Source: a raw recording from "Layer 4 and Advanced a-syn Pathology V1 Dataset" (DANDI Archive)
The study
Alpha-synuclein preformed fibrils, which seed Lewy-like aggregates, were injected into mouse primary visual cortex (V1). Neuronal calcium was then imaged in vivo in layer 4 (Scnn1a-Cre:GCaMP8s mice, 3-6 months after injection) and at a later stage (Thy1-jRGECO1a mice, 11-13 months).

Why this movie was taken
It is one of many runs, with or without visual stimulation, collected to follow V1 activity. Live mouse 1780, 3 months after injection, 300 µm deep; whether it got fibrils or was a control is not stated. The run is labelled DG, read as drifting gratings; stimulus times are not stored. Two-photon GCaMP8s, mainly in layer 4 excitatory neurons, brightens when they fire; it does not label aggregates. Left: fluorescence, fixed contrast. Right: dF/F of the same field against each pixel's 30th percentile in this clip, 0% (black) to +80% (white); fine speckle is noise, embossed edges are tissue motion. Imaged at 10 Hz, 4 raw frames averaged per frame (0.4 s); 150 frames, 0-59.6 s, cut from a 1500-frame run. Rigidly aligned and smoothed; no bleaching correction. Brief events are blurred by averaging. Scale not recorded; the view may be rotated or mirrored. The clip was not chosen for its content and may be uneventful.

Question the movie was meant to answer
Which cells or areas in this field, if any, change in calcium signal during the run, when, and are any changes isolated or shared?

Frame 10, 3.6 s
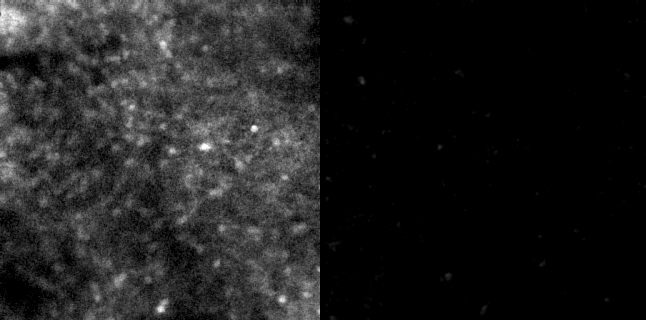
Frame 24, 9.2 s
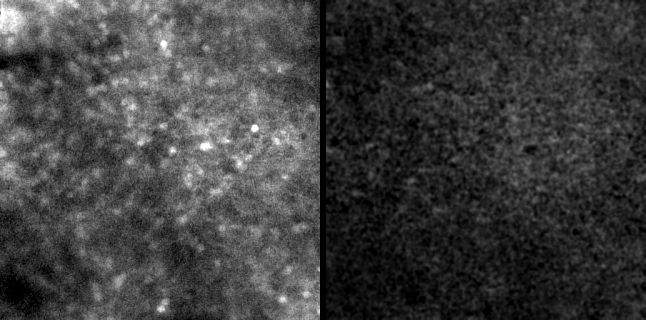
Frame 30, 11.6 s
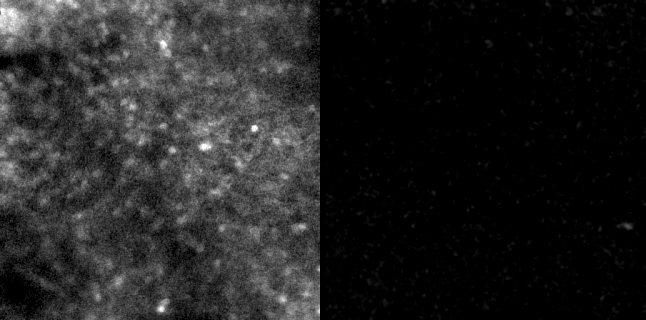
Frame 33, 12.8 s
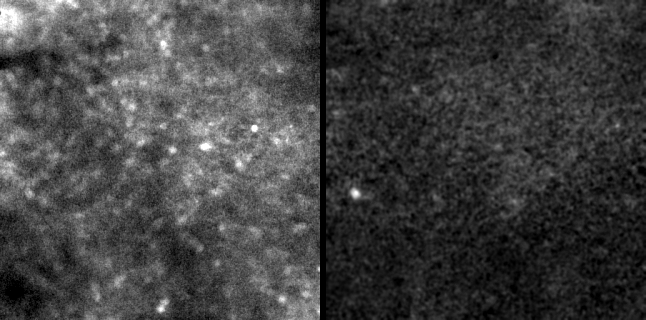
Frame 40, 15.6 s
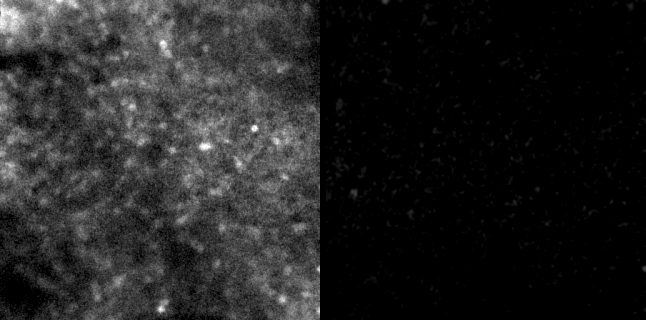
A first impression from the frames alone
Individual elements seem to re-fire at about 16 or 32 s, as expected if an orientation or direction sequence repeats. Frames and notes: the upper lower-edge element rises at 1.6, 16.8-17.2 and 33.6-34.8 s, with a faint spot near its position at 47.6 s. The beyond-shadow pair fires at 29.2-30.8 and again at 45.2 s, 16 s later. Sites matching the element near the shadow's end and the one below the central spot are raised together at 18.0-18.4 s and again around 49.2 s, about 31-32 s later. Known: many V1 cells are orientation tuned and respond to opposite directions of the same orientation. Inference: with 4 s per trial, eight ordered directions would repeat every 32 s and each orientation every 16 s. Few events and 1-2 s of jitter make chance possible, and some elements also fire off this schedule (33.2, 24.0 and 56.8 s).

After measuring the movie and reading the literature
Repeat cell firing shows no clear 16/32-second schedule
A few cells in the mouse visual cortex light up more than once in this minute, but across the cells that do so, repeats 16 or 32 seconds apart (8 of 51) are no commoner than chance predicts, so this clip does not reveal a repeating order of grating directions.

Layer 4 neurons in mouse visual cortex are often tuned to grating orientation. In a fixed grating sequence, a tuned cell should brighten each time its orientation returns. The first reader saw repeats 16 or 32 s apart and inferred eight ordered directions of 4 s each. The decisive test, comparison with the grating order, cannot be run: it is not stored.

The count speaks against a general schedule. Of 116 sites, 39 had two or more events. Eight of their 51 intervals were near 16 or 32 s; 7.5 were expected from shuffling cycles while keeping each event's place in the 4 s cycle (p 0.47). A looser null gave 5.1 expected (p 0.11). None of five other movies shows an excess.

The flashes themselves are mostly real. The upper lower-edge element brightens at 1.6, 17.2 and 34.0 s; the distant pair at 29-30 s and 45.2 s, one member weakly; the third pair at 18 s and 48-49 s, one member marginally. Residual motion is at most 0.3 px and an inverted-signal control found 2 events against 156. Some claimed times fall in the frames that match the mean image worst, so a small depth change may contribute.

The same elements also break the schedule: further peaks at 21.6, 33.2, 54 and 57 s, and no return of the third pair at 34 s. Against my reading, the shadow-end and below-central sites have low unadjusted p for 32 s recurrence (0.007 and 0.032). They were chosen for that, among twelve tests, so they do not decide it.

Planted repeats show what could be missed. With flashes like the typical detected ones, a half-reliable 16 s repeat in a tenth of sites was found in 90% of runs; half-reliable 32 s repeats in only 25-80%. Fainter flashes were largely missed. Rare, weak or 32 s-only repeats remain possible.

Why does the eye see a schedule? The field pulses every 4.04 s, a 4 s fold explaining 40% of its variance, and events cluster within that cycle (p 0.0036). Intervals are pulled toward multiples of 4 s, so some land on 16 or 32. That the pulse follows grating trials is inferred; a weak version appears in the spontaneous run, and its phase does not match between two same-mouse runs.

The firmest remaining feature is one co-active pair (r 0.73; rank p 0.007 against circular shifts), picked for being co-active. Grating tuning at this depth is established (PMC7092962), and another study randomised its eight directions (PMC6448874). Nothing new is left.

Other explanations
1. Fixed eight-direction order visible only in a few cells: about 12%. For: lower-edge element at 1.6/17.2/34.0 s; low unadjusted 32 s p for the shadow-end and below-central sites. Against: 8 of 51 intervals against 7.5 expected; 0 of 5 other movies; four of the five claimed elements (upper lower-edge, the beyond-shadow pair, shadow-end) also peak off schedule; no return at 34 s for the third pair, though direction preference could excuse that.
2. Randomised or longer grating sequence with tuned cells: compatible with all of this and not separable, because order is not stored; one form of the best explanation. PMC6448874 randomised its eight directions.
3. A co-active pair rather than a schedule, for the beyond-shadow pair only: about 75% for that pair. r 0.73 over about 128 px, above 99.95% of 6,555 distant pairs; largest value over 141 circular shifts 0.38, rank p 0.007, the smallest attainable. One pair, three shared cycles, chosen for being co-active. Shared tuning, shared state, or processes of one cell are untested.
4. Motion, focus change or noise: about 5% for the main events. Residual shift is at most 0.3 px and the inverted control is nearly empty. But frames 4-6 and 122-123 match the mean image worst (0.955-0.969), so 1.6 s and 48.4-49.2 s, two of the claimed times, may include a small depth or shape change as well as activity.

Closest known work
Nearest opened: PMC7092962 (passages), depth dependence of grating responses in mouse V1. Same: two-photon grating responses at 300-350 um. Differs: 16 directions, 6.5 s stimuli, 13 s blanks, stimulus-based analysis; around 90% of layer 4 cells responsive.
PMC6448874 (passages): 8 directions, 3 s grating and 5 s grey, five repeats, randomised order. Shows that a fixed order cannot be assumed; indicator and labelling differ.
PMC4338011 (passages): 8 directions of about 3 s, 8 trials each; response to the opposite direction stronger under anaesthesia. Differs: OGB-1 dye, known stimulus times.
PMC8376248 (search opening only): recurring co-active groups in layer 2/3; not opened.
PMC8643497 (search opening only): cortical circuit dysfunction after striatal synuclein seeding; not opened.
Left as new: nothing.

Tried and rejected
Tests the claim needs that cannot be run: recovering the grating order, and event histograms over the full 150 s run; only 59.6 s is available.
- Trial-vector similarity, four phase offsets, six movies: no excess at 16 or 32 s. Weak test when few cells repeat; trial shuffling is biased against distant lags because neighbouring trials correlate; the local-excess version is also negative.
- Per-ROI folding at 8-32 s: 0 of 116 sites at 16 s and 7 of 116 at 32 s (null 95% limit 11) at p<0.05; same shuffling bias, so the zero is partly the method. The nearest detected site used there for the shadow-end element was about 20 px off, so those element values were discarded and redone on exact discs.
- 24 s hump in rec_16239061: p 0.054-0.085 before correcting for lags. A 20 s excess there, p 0.046-0.058, also uncorrected.
- First interval test gave 7 multi-event sites in the main movie, too few; thresholds lowered.
- Run-locked phase: peak time modulo 4 s from run start differs between the two clear same-mouse runs (1.79 and 3.50 s), so no clock common to both file starts was found; this goes against a simple fixed start of gratings.
- Light leak: 4 s amplitude scales with local fluorescence (6-8% of F0), arguing against a simple additive leak; brightness-scaling artefacts are not excluded.
- Display and averaging: 4-frame averaging blurs events by 0.4 s and the 30th-percentile baseline scales each pixel, but neither makes 16 or 32 s intervals; the 60 s excerpt does limit each site to a few events, which makes chance patterns easy to see.

